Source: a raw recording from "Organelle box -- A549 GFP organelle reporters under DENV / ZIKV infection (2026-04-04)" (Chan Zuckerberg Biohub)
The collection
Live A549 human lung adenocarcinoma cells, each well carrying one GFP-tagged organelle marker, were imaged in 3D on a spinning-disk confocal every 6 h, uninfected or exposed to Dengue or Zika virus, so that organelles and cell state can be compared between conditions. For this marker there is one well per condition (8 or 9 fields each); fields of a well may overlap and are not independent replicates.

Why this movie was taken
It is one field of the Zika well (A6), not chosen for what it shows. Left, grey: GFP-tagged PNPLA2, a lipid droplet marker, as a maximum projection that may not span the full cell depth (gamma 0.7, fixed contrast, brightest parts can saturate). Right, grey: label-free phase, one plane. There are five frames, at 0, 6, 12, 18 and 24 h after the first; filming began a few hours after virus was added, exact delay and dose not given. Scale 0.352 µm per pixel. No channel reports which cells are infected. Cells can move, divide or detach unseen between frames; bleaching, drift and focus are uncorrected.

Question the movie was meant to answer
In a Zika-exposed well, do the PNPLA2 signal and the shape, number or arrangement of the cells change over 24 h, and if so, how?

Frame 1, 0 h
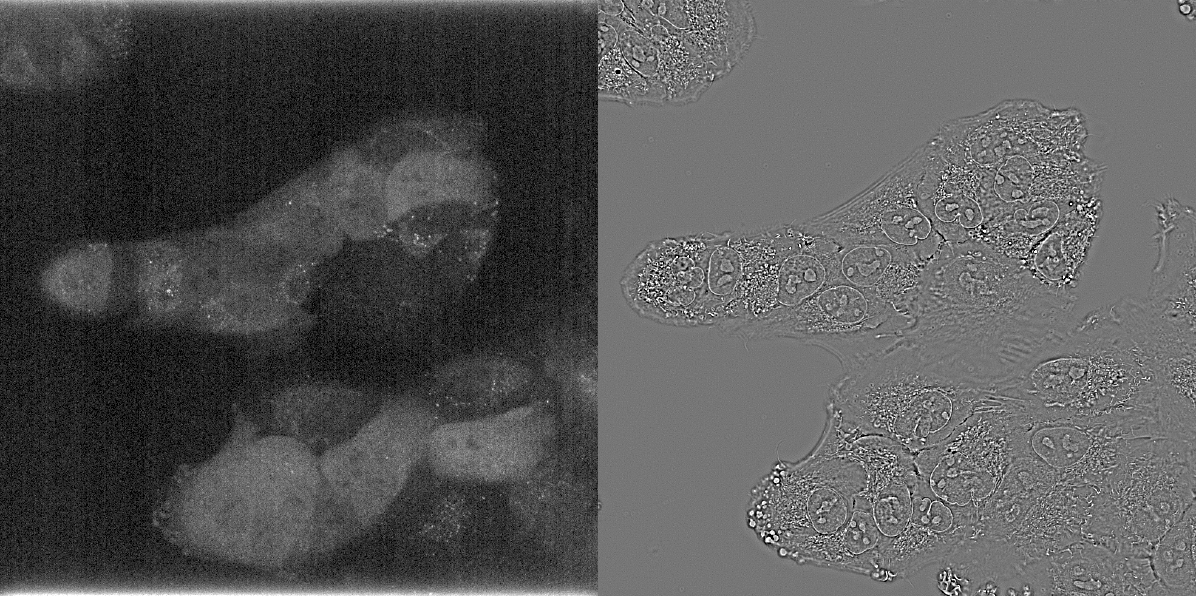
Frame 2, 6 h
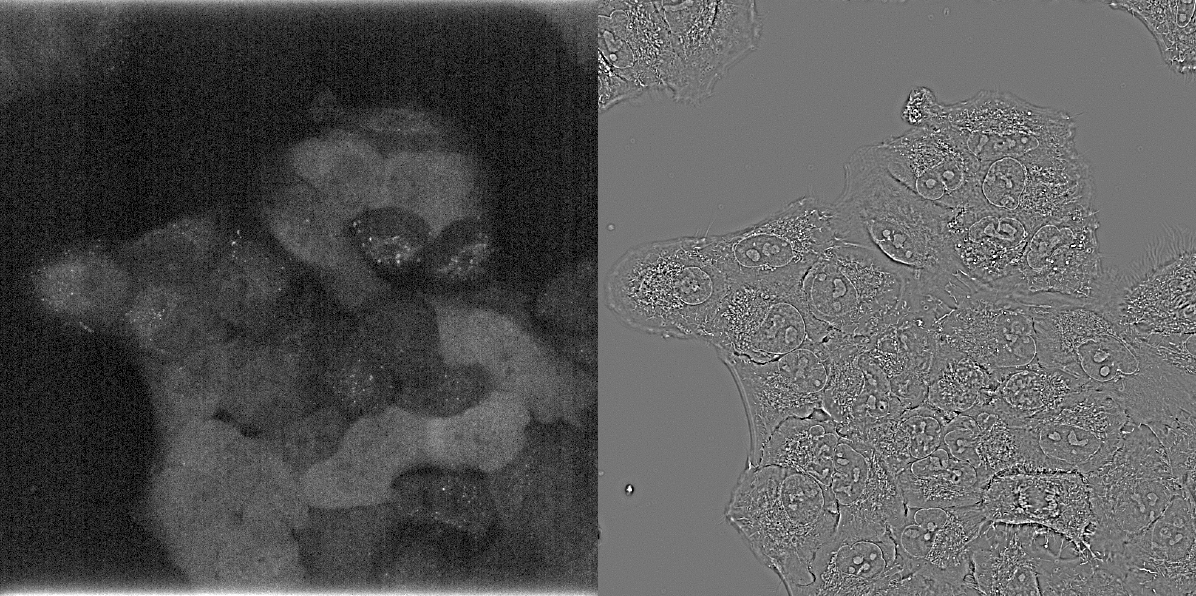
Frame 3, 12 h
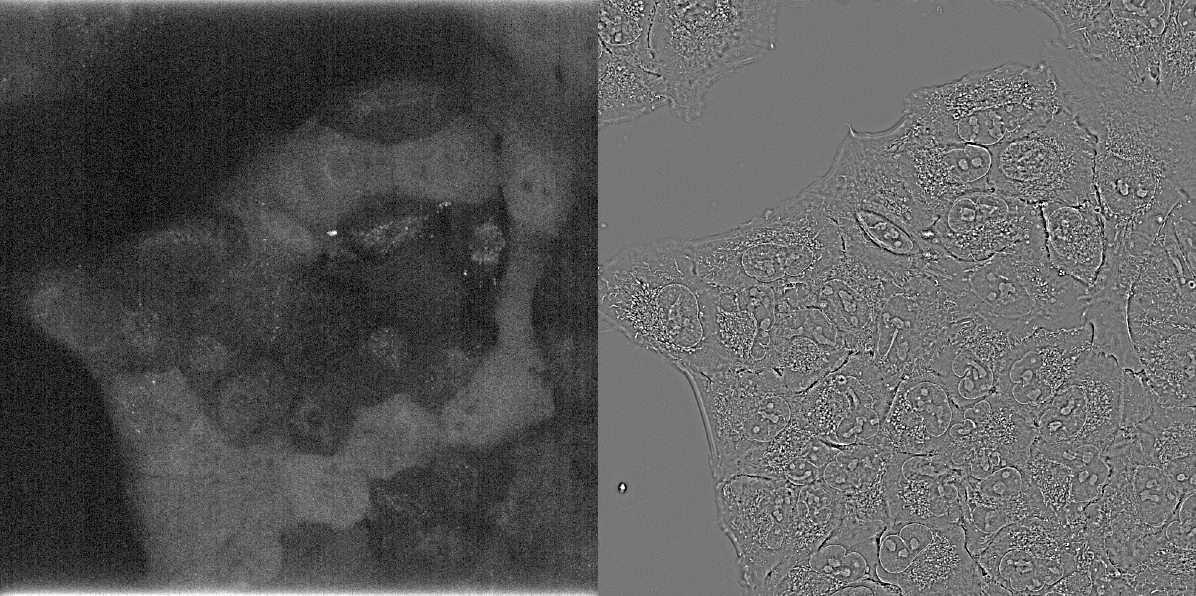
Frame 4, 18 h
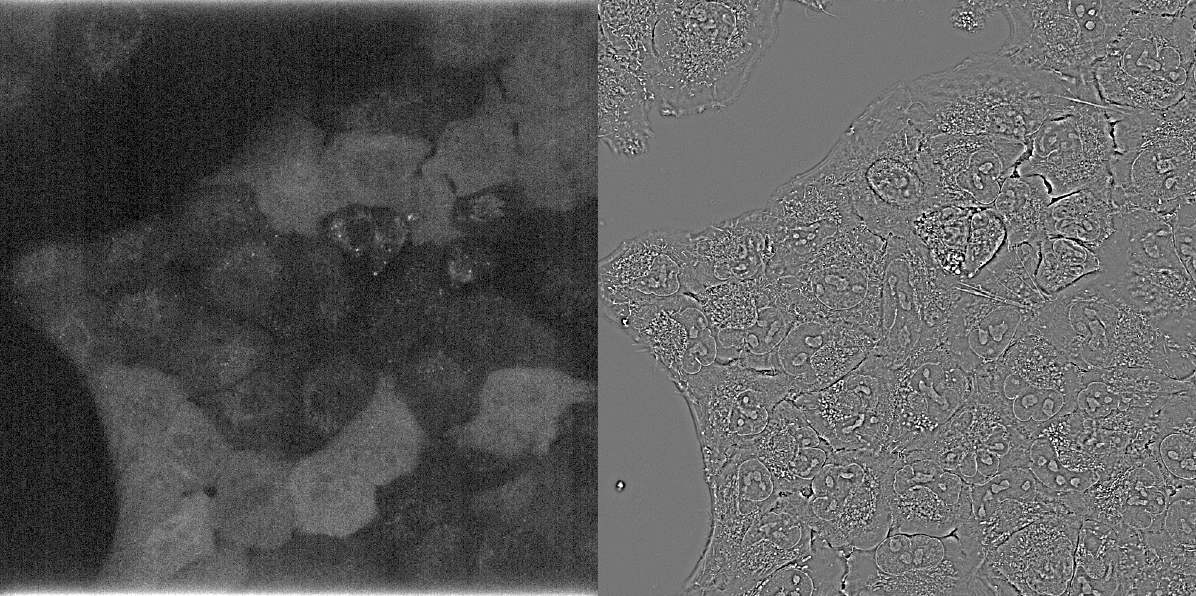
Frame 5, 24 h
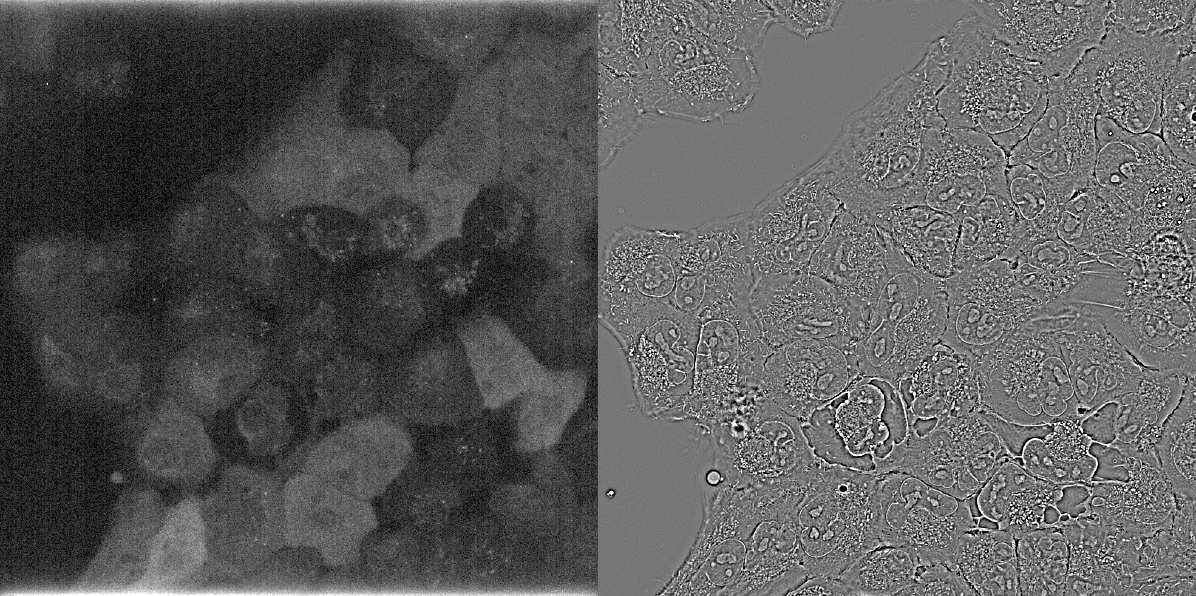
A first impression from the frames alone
Smooth clear compartments appear around several cells within one 6 h interval. Seen: at 24 h several cells are bordered by smooth, scalloped clear spaces that were absent at 18 h. One cell is compact inside a ring nearly empty of PNPLA2, while cells further along adjoin closed, round-walled spaces with thin partitions. Established: Zika can swell the ER into large vacuoles before a paraptosis-like death in other cell types. Inference: the partitioned compartments fit vacuoles better than retraction gaps, although the cusped ring could be a gap. The earlier notes record no such spaces in three uninfected fields at 24 h, and vacuole-ringed cells in two other fields of this Zika well. This is the best candidate for a viral effect, but it comes from one well with no infection marker.

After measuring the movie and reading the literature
Clear spaces appear in a Zika-exposed cell sheet
Between 18 and 24 hours of filming, smooth clear spaces opened around a few lung cells in one Zika-exposed field, and our measurements cannot tell swollen vacuoles inside the cells from gaps between them.

The decisive tests could not be run: no extracellular dye, membrane or ER marker, viral antigen, depth stack or intermediate frame exists in these movies. What is seen is that at 24 h one ringed cell and a row of about 2-3 cells are bordered by smooth clear spaces absent at 18 h. This form occurs in none of five other movies.

The ring, 32 µm across, surrounds a compact core of 20 µm; its GFP is about half the core's but above open medium. The row has spaces of about 9-10 µm and smaller round chambers with thin partitions.

The first reader judged vacuoles a better fit than gaps. Measured against both kinds of object in the dataset, that is not established. In favour, rims are brighter than every reference gap in 5 of 7 spaces, and lumens are rougher than every gap in 7 of 7. Against, 6 of 7 are wider than every reference vacuole, mean level inside is above every vacuole in 4 of 7, texture is nearer gaps in 7 of 7, and relative GFP is below every vacuole in 4 of 7. Trough depth does not discriminate. Size and neighbour thickness confound most of these. I put gaps between contracting cells at 0.5 and vacuoles at 0.4.

Vacuole-like chambers do appear at 24 h elsewhere: one cell in Zika field 2, about three in dengue field 8, in none of three uninfected fields. Only the dengue honeycomb around the nucleus is unmistakable. A contrast count supports a change in this field and the dengue field; in Zika field 2 it is marginal after masking debris. With one well per condition, viral cause is untested.

Could the data's form have produced it? The spaces themselves, no: they appear in phase and reduce GFP. Their apparent nature, yes. Phase is one plane, so a roof or floor of cytoplasm is invisible; filtering in the reconstruction may sharpen rims; the GFP projection adds haze and may miss part of the depth; 6 h sampling hides formation; and I chose the sites by eye.

The record reports no such result. The nearest opened paper in the same cells reports rounding and detachment of Zika-infected A549 from about 24 h after infection (PMC9431523); the nearest on vacuoles concerns neural progenitors (PMC9555206). What is left as new is only the appearance, in one field. The archive's existing 3D phase volumes would be the cheapest next test: a vacuole should have cytoplasm above or below, a gap should not.

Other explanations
1. Vacuoles inside cells, some merged (about 0.4). For: rim peak in the vacuole range in 4 of 7; small round chambers; vacuole-like chambers in both other infected fields. Against: the size, mean-level, texture and GFP comparisons above. The comparison is imperfect: small size alone darkens vacuoles and raises their texture; thick neighbours alone would brighten gap rims; and the Zika 2 chambers lie at the cell edge, so calling them vacuoles is itself by eye. Only the dengue honeycomb around the nucleus is unmistakable.

2. A mixture, with a gap around the ringed cell and vacuoles in the row. Not separable here; included in the two probabilities above.

3. Mitotic rounding or engulfment of the core cell (about 0.05). Against: nuclei with nucleoli in the core and row cells; a rounded, probably dividing uninfected cell looks different.

4. Focus or reconstruction artefact (about 0.03). Against: GFP is reduced in the same places, though only weakly in some.

CAUSE, a separate axis: virus against stress, crowding or well differences cannot be decided. For virus: 0 of 3 uninfected fields have vacuole-like cells, including the most crowded field. Against: one well per condition, no infection marker, this form in 1 of 2 Zika fields viewed.

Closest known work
Nearest opened, same cells: PMC9431523 (passages). Zika in A549; impedance falls from about 24 h after infection, with cell rounding and then detachment. Same: cell line, virus, loss of spread shape. Different: bulk impedance and low-power images; the passages read do not mention vacuoles or clear spaces.

Nearest opened, vacuoles: PMC9555206 (passages). Zika-infected human neural progenitors form vacuoles, reduced by heparin. Different cells, with electron microscopy.

PMC7508361 (passages): vacuolization of Zika-infected human myoblasts at 48 h by electron microscopy. Different cells, later time.

PMC6971992 (review, passages): Zika-induced ER vacuolization and paraptosis-like death.

PMC5470047 (Monel et al. 2017): not openable. Known here through citing papers: massive ER-derived vacuoles in Zika-infected HeLa cells, fibroblasts and astrocytes.

PMC8121593 (abstract only): vacuolization of dengue-exposed monocytic phagocytes. PMC4018392 (abstract only): tick-borne encephalitis virus, vacuoles and dilated ER in Caco-2.

Left as new: only the close-up form of the spaces in one live A549 field, of unknown nature.

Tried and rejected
- Automatic detector of closed dark bodies: 24, 36 and 44 in the three infected fields at 24 h, 9, 11 and 1 uninfected. It also marked debris and missed most of the large spaces it was meant to find, so it is not evidence.
- Bright-beside-dark pixel count: 18 to 24 h rises of 2704 to 4989, 2591 to 4352 and 2625 to 6064 in infected fields; no uninfected frame exceeds 2816. But uninfected field 3 also rises (1250 to 2417). With debris masked by hand at 24 h only, the infected values are 4652, 3037 and 5247 against 2007-2418. Zika 2 is then marginal, and at the strictest threshold its 978 sits near the uninfected range (569-852 at 24 h, up to 945 at 18 h). Chosen after seeing the images; measures contrast, not vacuoles.
- GFP cannot separate vacuole from gap: neighbour haze shifts the background.
- The first radial-profile script stopped at a failed seed; rerun as a check.
- My earlier draft preferred vacuoles (0.5), stated fewer gap sites than a check measured, and omitted the vacuole values for texture, mean level and relative GFP. Corrected here.
- The first reader's second vacuole-ringed Zika field was not identified; only one other Zika field was opened.

